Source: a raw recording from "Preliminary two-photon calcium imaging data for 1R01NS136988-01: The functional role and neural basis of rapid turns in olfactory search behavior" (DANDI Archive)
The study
GLNO neurons are thought to carry self-motion information through the paired noduli to the compass (EPG) neurons, which track heading. The authors image GLNO neurons in tethered flying Drosophila during mechanical or visual stimulation simulating rotation at different speeds, to ask how mechanosensation contributes to estimating self-rotation in rapid turns.

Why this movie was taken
It is one of many recordings, here a visual yaw motion session in a 3-day-old female (sub-29). R76E11-Gal4 drives GCaMP7f and tdTomato. Left panel: GCaMP7f, brighter with calcium. Right panel: tdTomato, an activity-independent reference, same field. The file's channel labels appear swapped; panels are assigned from their dynamics. The two noduli lie one above the other; which is the fly's left is not stated, and the picture may be rotated or mirrored. The clip is a 59.69 s excerpt (raw frames 1628-2569 of 3104), 6 raw frames averaged per frame, about 0.38 s apart. Background was subtracted and the image smoothed; contrast is fixed but differs between panels. No motion or bleaching correction was applied here. Stimulus times, wing movements and scale are not given.

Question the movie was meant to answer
Does GLNO calcium in the two noduli change during visual yaw motion in flight, and if so, when and in which nodulus, relative to the tdTomato reference?

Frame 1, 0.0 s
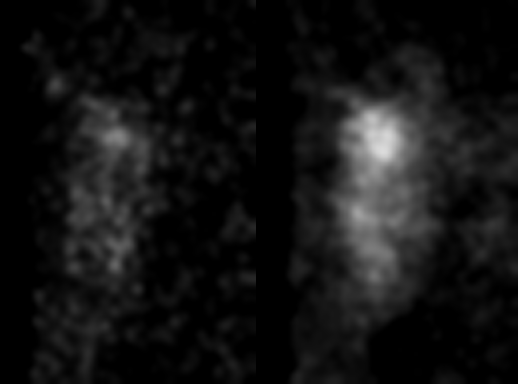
GLNO neurons carry signals from the lateral accessory lobe and gall into the paired noduli of the central complex. In the connectome their nodulus terminals contact PEN neurons (PMC9477501), which are thought to shift the EPG heading bump around the compass as the fly turns. When GLNO neurons were activated with light in isolated circuits, PEN neurons were inhibited (PMC6150698), so an active GLNO side probably restrains the PEN neurons entering that nodulus. A rotation signal would be expected as calcium that differs between the noduli: one side rising, the other staying low or falling, depending on turn direction. Here a tethered, flying fly receives visual yaw motion, and GCaMP7f in the GLNO terminals tests whether the pathway responds and on which side. tdTomato controls for tissue movement, focus and expression.

At this moment the GLNO terminals probably sit at low calcium. GCaMP7f is faint and patchy through both noduli, with no strong excess in either. Its one brighter spot, in the upper nodulus, lies where tdTomato is also strongest, so it probably reflects denser labelled terminals or better focus there rather than selective activation. The lower nodulus is dimmer in both markers, consistent with that reading. Without stimulus times, I cannot say whether this is rest or part of a stimulus; this frame serves as a provisional reference for later changes in GCaMP7f that tdTomato does not share.

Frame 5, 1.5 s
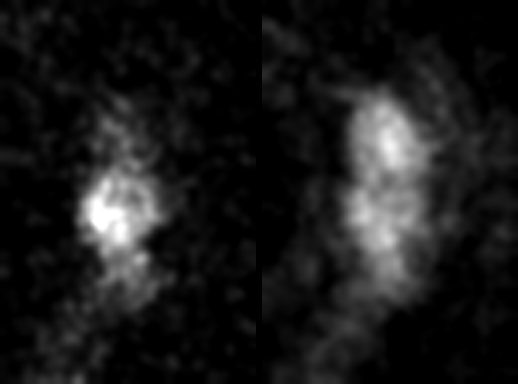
GLNO terminals in the lower nodulus have become strongly active while those in the upper nodulus stay near their earlier level, so the pathway is now clearly one-sided. GCaMP7f stays faint in both noduli through about 0.8 s, begins to rise in the lower nodulus at 1.1 s, then surges there by 1.5 s to more than four times its starting level. This supports the first note's reading of low calcium at the start.

tdTomato in the lower nodulus also brightens in that frame, but by only about a fifth, so movement or focus cannot explain the surge; some GCaMP7f light leaking into the reference channel could produce so small a matching rise. The likely cause is a burst of firing in the GLNO neurons supplying that nodulus, opening voltage-gated calcium channels in their terminals. The signal is strongest in one part of the nodulus, perhaps because terminals there are denser or more strongly recruited.

Such an imbalance is what a directional rotation signal should look like, and would probably inhibit PEN neurons more in one nodulus than the other. Whether visual motion or the fly's own attempted turn triggered it cannot be told without stimulus and wing records.

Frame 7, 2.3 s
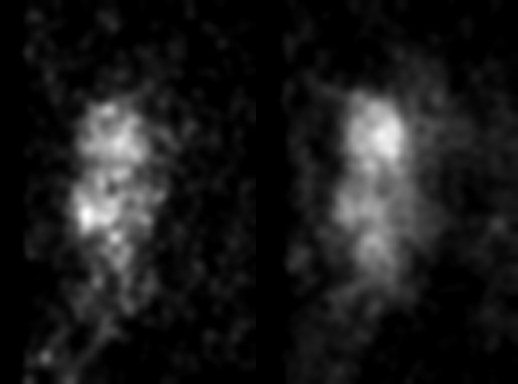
GLNO activity is shifting from strongly one-sided to shared between the noduli. The terminals of the lower nodulus pass their peak: GCaMP7f is still high but weaker at 1.9 s, and lower again at 2.3 s, though one part remains bright. The upper nodulus stays faint through 1.9 s, then brightens more than threefold within one frame.

tdTomato in the upper nodulus rises by only about 5%, so its GCaMP7f increase reflects calcium entering those terminals. tdTomato in the lower nodulus falls back at 2.3 s toward its level before the surge. A small brain shift occurs in this frame and may contribute to the lower side's dimming, but the reference also rose and fell with the lower side's GCaMP7f, as leaking GCaMP7f light would make it do. Weaker firing, with calcium being pumped out of the terminals and GCaMP7f releasing it, probably explains most of the decline.

The GLNO neurons supplying the upper nodulus are thus recruited as drive to the lower side wanes. This would reduce the left-right imbalance reaching PEN neurons, as expected if the rotation signal were ending or reversing, but the upper side has not overtaken the lower, and one frame cannot separate these.

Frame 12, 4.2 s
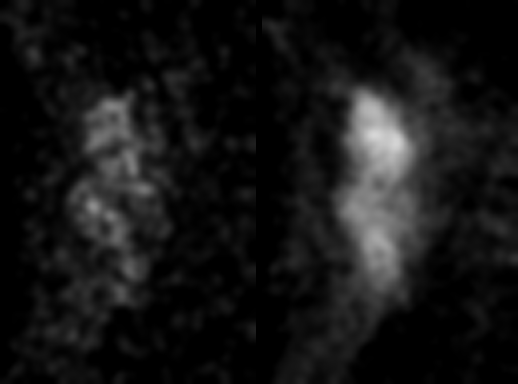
The one-sided activity in GLNO terminals has reversed and then faded. The lower nodulus still leads in GCaMP7f at 2.7 s, the upper one is ahead by 3.1 s, and by 3.4 s the upper nodulus clearly exceeds a now faint lower one. The lower side's tdTomato holds steady over this stretch, so its terminals really are losing calcium, probably because their firing has dropped and calcium is being cleared. This weakens the earlier suggestion that movement explained part of that decline.

The upper side's activity is real recruitment as well: after a dip at 2.7 s it climbs to about four times its level at 1.9 s, while tdTomato there rises by less than a fifth. The excess therefore combines fresh calcium entry above with loss of drive below, as a briefly reversed rotation signal would.

By 4.2 s the upper terminals have dimmed to about half, and the two sides are nearly equal and weak; the slight brightening of the lower ones in that frame is too small to count as recruitment. PEN neurons now probably receive weaker, more balanced inhibition. What ended the episode, stimulus or turning, remains unknown.

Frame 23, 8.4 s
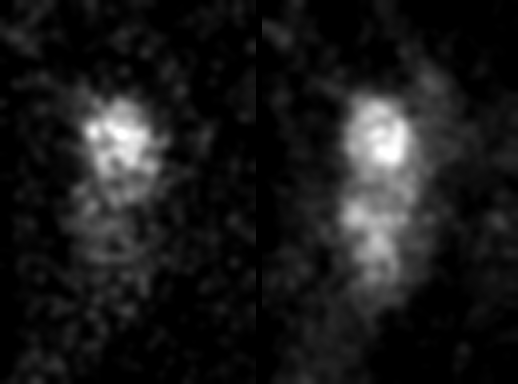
GLNO terminals in the upper nodulus are now strongly active while the lower ones stay much weaker, the mirror image of the surge at 1.5 s. Both noduli first fell quiet: GCaMP7f was faint from 5.0 to 6.9 s while tdTomato persisted, so the terminals stayed in view with little calcium. Some of the weak signal left at 4.2 s was therefore probably residual calcium.

The upper terminals then brighten sharply between 7.3 and 7.7 s, doubling within one frame, and the active region widens by 8.4 s. tdTomato does not rise at 7.7 s, so calcium entry from renewed firing is the likely cause; it brightens modestly there by 8.4 s, when a matching small rise could come from movement or from GCaMP7f light in the reference channel. The lower nodulus lifts only slightly, mostly beside its border with the upper one.

The upper side can thus be recruited largely alone, without a preceding lower-side episode. This fits opposite rotation directions driving opposite noduli, with inhibition of PEN neurons now probably biased the other way, though stimulus direction and the fly's own turning remain unknown.

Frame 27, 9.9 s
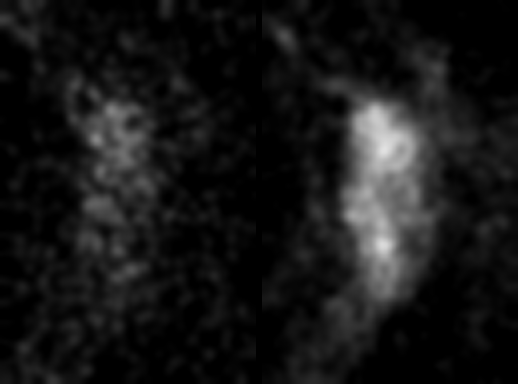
The upper-nodulus GLNO terminals hold their activity for more than a second and then switch off, returning the pathway to a weak, nearly balanced state. GCaMP7f there stays high through 9.2 s, drops sharply by 9.6 s and is close to the lower side's faint level by 9.9 s. Because the indicator fades this fast once drive ends (in fly visual neurons its half-decay is about 0.3 s; PMC10060165), the earlier plateau probably needed continued firing rather than one brief burst. The decline then reflects calcium being cleared from terminals whose firing has dropped.

tdTomato in the upper nodulus dims by about a sixth while GCaMP7f loses more than half its signal, so a small shift or light leaking between channels may contribute but cannot explain the loss.

The lower terminals stay faint throughout, even as their tdTomato increases. Unlike the first episode, this one ends without the opposite nodulus taking over at once, so strong drive on one side need not hand over directly to the other. The bias reaching PEN neurons has probably largely gone, as expected if a rotation signal stopped rather than reversed.

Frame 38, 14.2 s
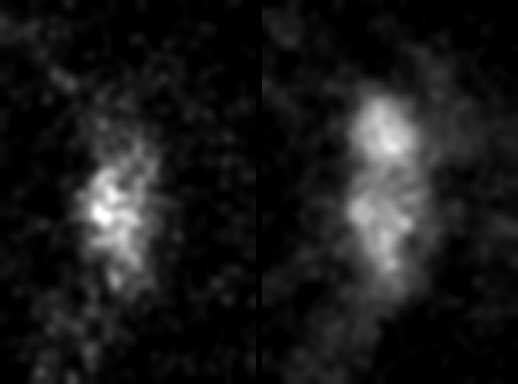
GLNO activity has switched sides within about 0.8 s, a clean reversal. Before it, the lower terminals are weakly to moderately active from 10.7 to 11.9 s, at about half their strongest level, and lead the upper ones slightly, so the pause after the last upper-side episode was not fully silent. They weaken by 12.2 s. The upper terminals then brighten in GCaMP7f at 12.6 s and strongly by 13.0 s, with the lower ones faint. By 14.2 s the lower terminals are strongly active and the upper ones have dropped to a faint level.

tdTomato rises and falls by about 15% with GCaMP7f in each nodulus in turn. Movement could add to this, but opposite changes that follow each side's calcium suggest some GCaMP7f light in the reference channel. The GCaMP7f swings are about threefold, so the switch reflects calcium. Probably the upper GLNO neurons stopped firing as the lower ones were recruited, through opponent inputs or inhibition between the two sides.

This is the reverse order of the switch near 3 s, so handovers can run either way. The inhibitory bias reaching PEN neurons has probably flipped, as expected if rotation reversed, but neither stimulus nor turn direction is known.

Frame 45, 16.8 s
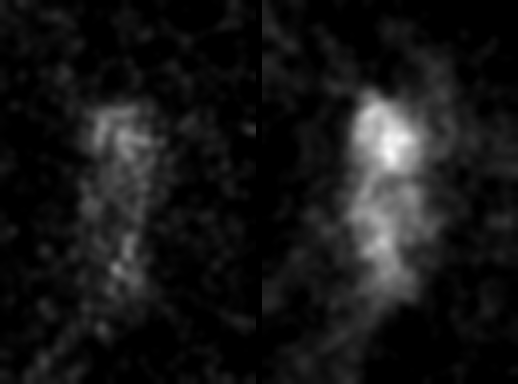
The GLNO terminals of the lower nodulus sustain their activity for at least a second and then shut down, leaving the pathway weak. GCaMP7f there stays high from 14.2 to 15.3 s, falls sharply by 16.1 s and is faint by 16.8 s. tdTomato in the same nodulus falls by only about 15% by 16.5 s, against a loss of well over half the GCaMP7f signal, so the terminals stayed in view while their calcium was cleared, probably because firing stopped.

This mirrors the upper side's plateau and rapid switch-off near 9.5 s, so each nodulus can carry a held signal rather than only a brief burst. The upper terminals stay quiet throughout the lower plateau, as expected if the two sides are driven in opposition.

They nearly double in GCaMP7f at 16.8 s while tdTomato rises by under a tenth, so recruitment of the upper side is probably beginning. The lower-side bias reaching PEN neurons has probably largely faded; a stopped, slowed or reversing rotation would explain this, though none was recorded.

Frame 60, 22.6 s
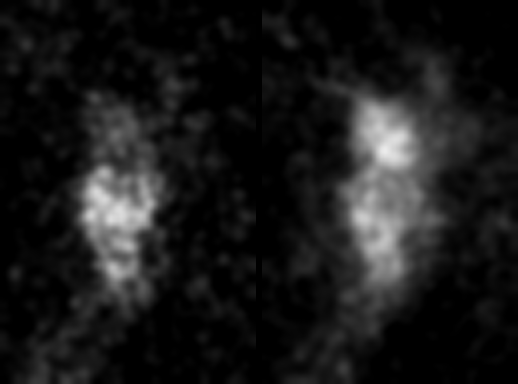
GLNO activity has passed to the upper nodulus, stayed there for more than four seconds, and then flipped to the lower one. The upper terminals are strongly active in GCaMP7f by 17.2 s, completing the rise that began at 16.8 s.

This is the longest one-sided episode so far, and it is not a flat plateau: the upper signal dips by about a quarter at 19.5 s and again at 20.7 s, recovers almost fully by 21.8 s and is faint by 22.6 s. tdTomato there varies much less, so drive to these neurons probably fluctuated or adapted while remaining lateralised.

By 22.6 s the lower terminals are active throughout their nodulus. tdTomato brightens by under a tenth there and dims above, in step with GCaMP7f as in earlier switches, so light leaking into the reference may account for it and movement need not. Like the 14.2 s reversal, this fits opponent drive to the two sides. The bias reaching PEN neurons has probably inverted again, perhaps because rotation reversed.

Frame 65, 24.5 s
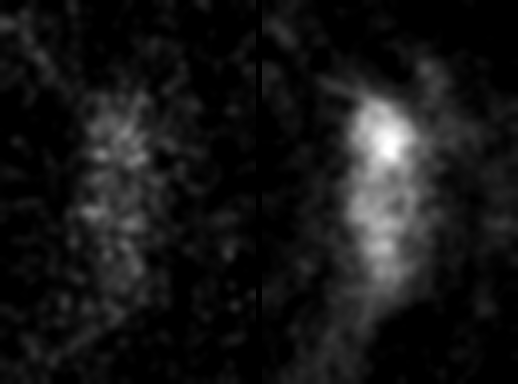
GLNO terminals in the lower nodulus hold their activity for about another second, then the pathway passes through a brief, moderate upper-side response and falls quiet. GCaMP7f stays strong below through 23.3 s and drops by 23.7 s, as the upper terminals brighten moderately. The two sides are about equal then, the upper side leads slightly at 24.1 s, and both are weak by 24.5 s.

tdTomato persists in the lower nodulus, so its loss mainly reflects calcium clearing after firing drops. At the upper nodulus's core tdTomato stays high at 24.5 s while its GCaMP7f fades, so lost focus cannot explain that fading. The earlier GCaMP7f rise there nearly doubles the signal while tdTomato gains about a tenth, so it too reflects calcium.

The order resembles the handover near 3 s, but this upper-side response reaches only about two-thirds of that one. Upper neurons may rebound when inhibition from the other side lifts, or rotation may have reversed briefly. PEN neurons probably now receive little bias.

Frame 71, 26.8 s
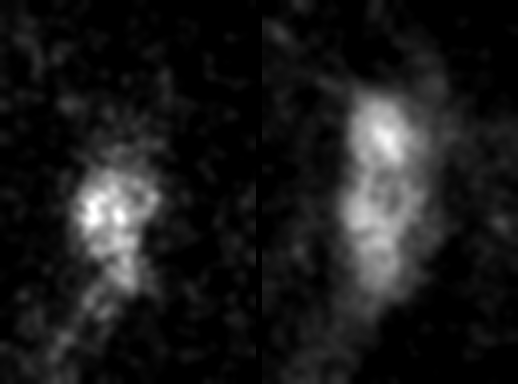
GLNO terminals in the lower nodulus are recruited twice: moderately, then strongly, with no upper-side episode between. GCaMP7f rises there at 24.9 s, eases through 25.6 s and is weak by 26.0 s. It then climbs at 26.4 s and is strong through most of the nodulus by 26.8 s. tdTomato there varies by no more than about 15%, so both rises mainly reflect calcium entry, though shifting tissue may alter which patches look brightest.

The neurite bundle leaving the lower nodulus also brightens in GCaMP7f, slightly with the first rise and more at 26.8 s, without a matching tdTomato gain. If these are the GLNO axons supplying that side, their firing is probably raising calcium along the axons as well as in the terminals.

The weaker first response suggests that drive to one side can be graded, by rotation speed or turn effort, for example. The upper terminals stay faint, so side switching is not an obligatory alternation. PEN neurons entering the lower nodulus are probably the more strongly inhibited again.

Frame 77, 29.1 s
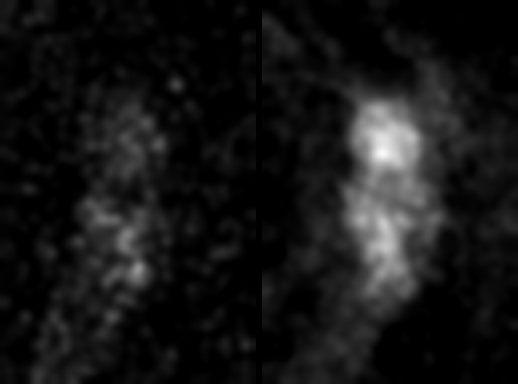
GLNO drive to the lower nodulus holds for about another second and then winds down, leaving the pathway weak and nearly balanced. GCaMP7f stays strong there through 27.9 s, then falls in steps at 28.3 and 28.7 s to a faint, patchy level by 29.1 s. tdTomato in that nodulus persists, so the terminals are still in view and have lost calcium. This fall is more gradual than the one-frame drop near 9.5 s, so firing probably tapered off here rather than stopping abruptly, as a slowing rotation or waning turn might produce.

The neurite bundle below keeps its GCaMP7f signal through 27.9 s and fades with the terminals while its tdTomato remains. This strengthens the suggestion that it contains the active GLNO axons. The patches that look brightest change from frame to frame, probably partly through tissue movement.

The upper terminals lift only slightly by 29.1 s, when tdTomato also brightens there, so recruitment is not established. PEN neurons probably now receive little directional bias.

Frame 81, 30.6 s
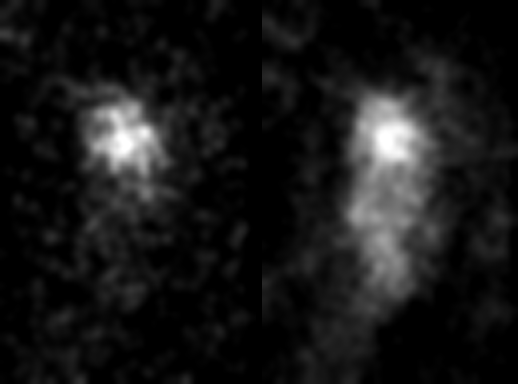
GLNO terminals in the upper nodulus are abruptly recruited after more than a second of weak activity on both sides. The lower terminals finish losing their residual GCaMP7f signal, with little left by 30.2 s, and the neurite bundle below fades with them. The upper terminals stay only slightly raised through 30.2 s, then more than double across most of their nodulus within one frame.

tdTomato at the upper nodulus brightens by about a seventh at 30.6 s, in step with GCaMP7f as in earlier episodes. Movement or light leaking into the reference could produce a change of that size, but neither can account for so large a GCaMP7f jump, which probably reflects calcium entry during a burst of firing.

Because drive to the lower side had already waned well before this surge, simple rebound from its inhibition is a less likely cause than at 23.7 s. New excitation, perhaps from rotation or a turn in the opposite direction, fits better. PEN neurons entering the upper nodulus are probably the more strongly inhibited again.

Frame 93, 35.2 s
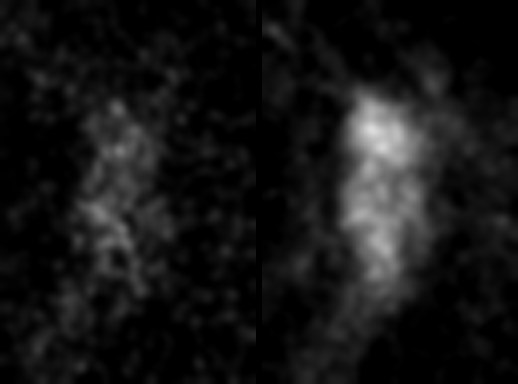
GLNO terminals in the upper nodulus stay active for nearly four seconds and then shut down, leaving the pathway weak with a slight lean toward the lower side. Their GCaMP7f signal eases by 33.7 s, recovers at 34.4 s and is faint by 35.2 s. tdTomato remains strong there, losing only some brightness at its core, so the collapse mostly reflects calcium clearing after firing drops. The dip and recovery resemble the episode from 17.6 to 21.4 s, suggesting that sustained drive to this side fluctuates.

A thin neurite running outward from the upper nodulus shows GCaMP7f signal at 32.1 and 34.4 s but little at 35.2 s, when its tdTomato is visible. It may be an axon supplying that side, though the signal is intermittent.

The lower terminals and nearby neurites brighten slightly at 35.2 s, but tdTomato also rises there, so early recruitment is not established. PEN neurons have probably lost most of the upper-side bias, as expected if rotation stopped or began to reverse.

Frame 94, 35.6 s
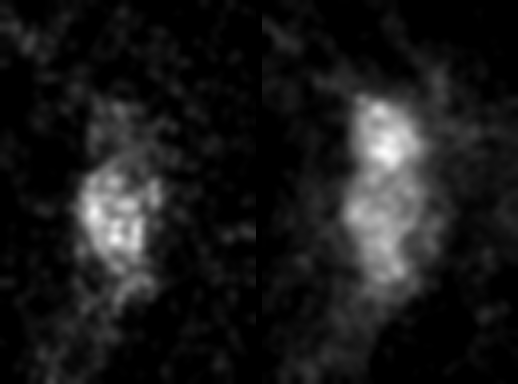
GLNO drive has flipped to the lower nodulus, completing another reversal: its terminals go from weakly raised to strongly active in GCaMP7f within one frame, while the upper ones stay faint. GCaMP7f more than doubles there while tdTomato gains about a tenth, so the surge reflects calcium entry, probably from a burst of firing. The slight lower brightening at 35.2 s, which I left open as possible movement, was more likely the start of this recruitment.

The lower side rises just as the upper side's calcium finishes falling, unlike at 30.6 s, when a quiet gap separated the two. This close handover fits opponent drive, with rotation reversing directly, but release from inhibition could also contribute. A strength this close to earlier lower-side episodes favours fresh excitation over rebound alone. It also comes 13 s after the lower side took over at 22.6 s, much as the upper-side start at 30.6 s followed the one at 17.2 s, so a repeating stimulus or turning rhythm may be setting the switches.

A short neurite just below the nodulus carries signal, and the bundle farther out is beginning to brighten. PEN neurons entering the lower nodulus are probably the more strongly inhibited again.

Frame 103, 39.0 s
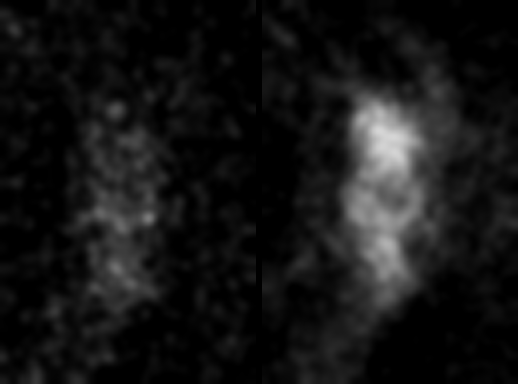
GLNO drive to the lower nodulus lasts about two seconds, nearly level throughout, then winds down to a weak, nearly balanced state. GCaMP7f there stays high from 35.6 to 37.5 s, varying by only about a tenth. The neurite bundle leaving the nodulus brightens alongside it, reaching its usual active level by 36.3 s and peaking near 37.5 s, without a comparable tdTomato gain. This again supports the bundle as the active axons; its somewhat later rise may mean that calcium builds up more slowly there than in the terminals.

The terminals then lose GCaMP7f steeply by 37.9 s, further by 38.3 s, and are faint by 39.0 s. tdTomato in the nodulus falls by only about a seventh, so the decline mainly reflects calcium clearing as firing drops. Its stepped course resembles the ending after 27.9 s.

The upper terminals show no clear recruitment afterward, so losing lower-side drive does not by itself trigger a strong rebound. PEN neurons probably now receive little directional bias, as expected if rotation slowed or stopped.

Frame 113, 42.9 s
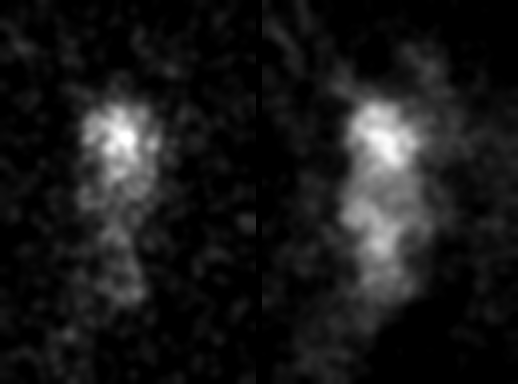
GLNO terminals in the lower nodulus are recruited again, more moderately than in their strongest episodes, before drive moves to the upper nodulus. GCaMP7f rises in the lower terminals by 39.8 s, strengthens through 40.9 s and is weaker again by 41.7 s. tdTomato there changes much less, so this mostly reflects calcium entering and then being cleared. The lull at 39.0 s was therefore a brief pause in lower-side drive, and this smaller return adds to the evidence from 24.9 s that the drive is graded.

Both noduli then carry weak, patchy GCaMP7f through 42.5 s, before the upper terminals more than double within one frame at 42.9 s. tdTomato rises there by only about 5%, so movement or leaking light cannot explain the surge. Because lower-side drive had largely gone beforehand, fresh excitation fits better than rebound, as at 30.6 s.

The order also repeats: as after 22.6 s, two bouts of lower-side activity lead into a strong upper one, and the upper surge comes about 12 s after the last. PEN neurons entering the upper nodulus are probably the more strongly inhibited again, perhaps because rotation reversed after slowing.

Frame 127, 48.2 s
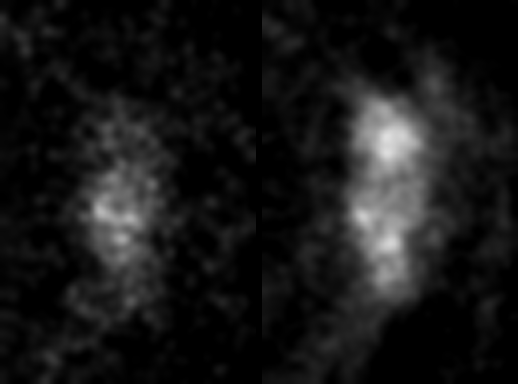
GLNO activity has moved from the upper nodulus to the lower one, but in a halting handover rather than a clean flip. The upper terminals peak in GCaMP7f at 43.2 s, weaken by about a third at 44.8 s and recover at 45.2 s while tdTomato changes by only a few percent. This is the third upper-side episode with a dip and recovery, so its drive probably fluctuates.

At 46.3 s both noduli carry moderate, patchy GCaMP7f. The lower rise has no matching tdTomato gain, so it probably reflects real recruitment while the upper terminals are still active or clearing residual calcium. Opposition between the sides therefore need not be all-or-none. The lower side does not hold: by 46.7 to 47.1 s it has faded and the upper terminals have recovered a clear lead. They weaken at 47.4 s, and only then do the lower terminals brighten moderately, at 48.2 s, with the upper ones faint. tdTomato also dims above, but by far less.

PEN neurons entering the lower nodulus are probably now modestly the more inhibited, perhaps because rotation slowed or wavered before reversing.

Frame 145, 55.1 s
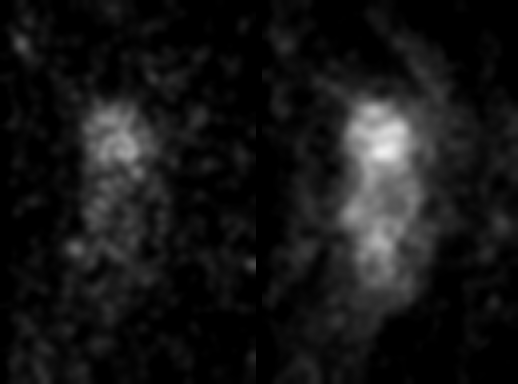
GLNO drive stays mainly on the lower side for about five seconds, with one interruption, before leaning toward the upper nodulus. The moderate lower signal at 48.2 s was the start of stronger recruitment: GCaMP7f is high from 48.6 s, falls steeply by 50.9 s to a low at 51.3 s, returns strongly by 52.0 s, peaks at 52.4 s and fades through 54.0 s. tdTomato in the lower nodulus varies by under a fifth, so these swings mostly reflect calcium entry and clearance.

The upper terminals lift only slightly during the interruption, to well under half of their episode level, and are fading by 52.0 s. The pause below therefore did not bring a real switch, and drive can lapse and return on the lower side as it does on the upper one. Two lower bouts in a row repeat the pattern of 35.6 to 41 s, each starting roughly 12 to 13 s later than its counterpart, as a recurring stimulus or turning rhythm would produce.

By 54.7 to 55.1 s the lower terminals are faint and the upper ones have doubled in GCaMP7f with almost no change in tdTomato, so recruitment above has begun. PEN neurons entering the upper nodulus are probably now slightly the more inhibited, perhaps because rotation slowed or reversed.

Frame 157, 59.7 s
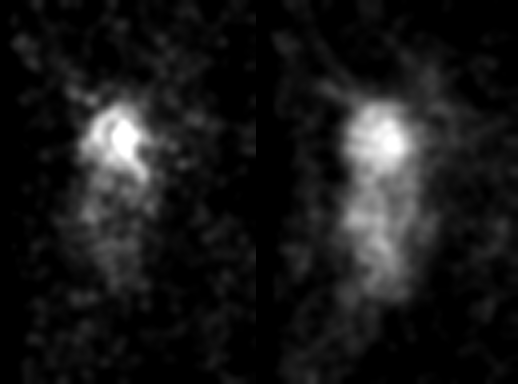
GLNO drive builds in the upper nodulus and is still strong when the clip ends, continuing the recruitment under way at 55.1 s. Its terminals brighten in GCaMP7f at 55.9 s and more fully by 56.2 s, dip by about a third at 57.4 s, then recover by 58.2 s and stay high through 59.7 s. tdTomato at the upper nodulus remains bright during the dip, so calcium really fell and rose again, probably as firing fluctuated. This is the fourth upper-side episode with a dip and recovery.

The lower terminals stay faint even during the dip, so a lapse on one side need not release the other. The upper side's outward neurite carries GCaMP7f from 56.6 to 58.9 s, about twice its quiet level and without a comparable tdTomato rise, so it probably contains the active axons supplying that side.

Across the clip, both noduli show mostly alternating calcium changes of about threefold, against about 15% in tdTomato. The upper-side starts at 17.2, 30.6, 42.9 and 55.9 s come about 13 s apart, so the alternation follows a repeating programme, as an opponent rotation signal would under repeated visual motion or steering. Which of these drives it requires the stimulus times and wing records.

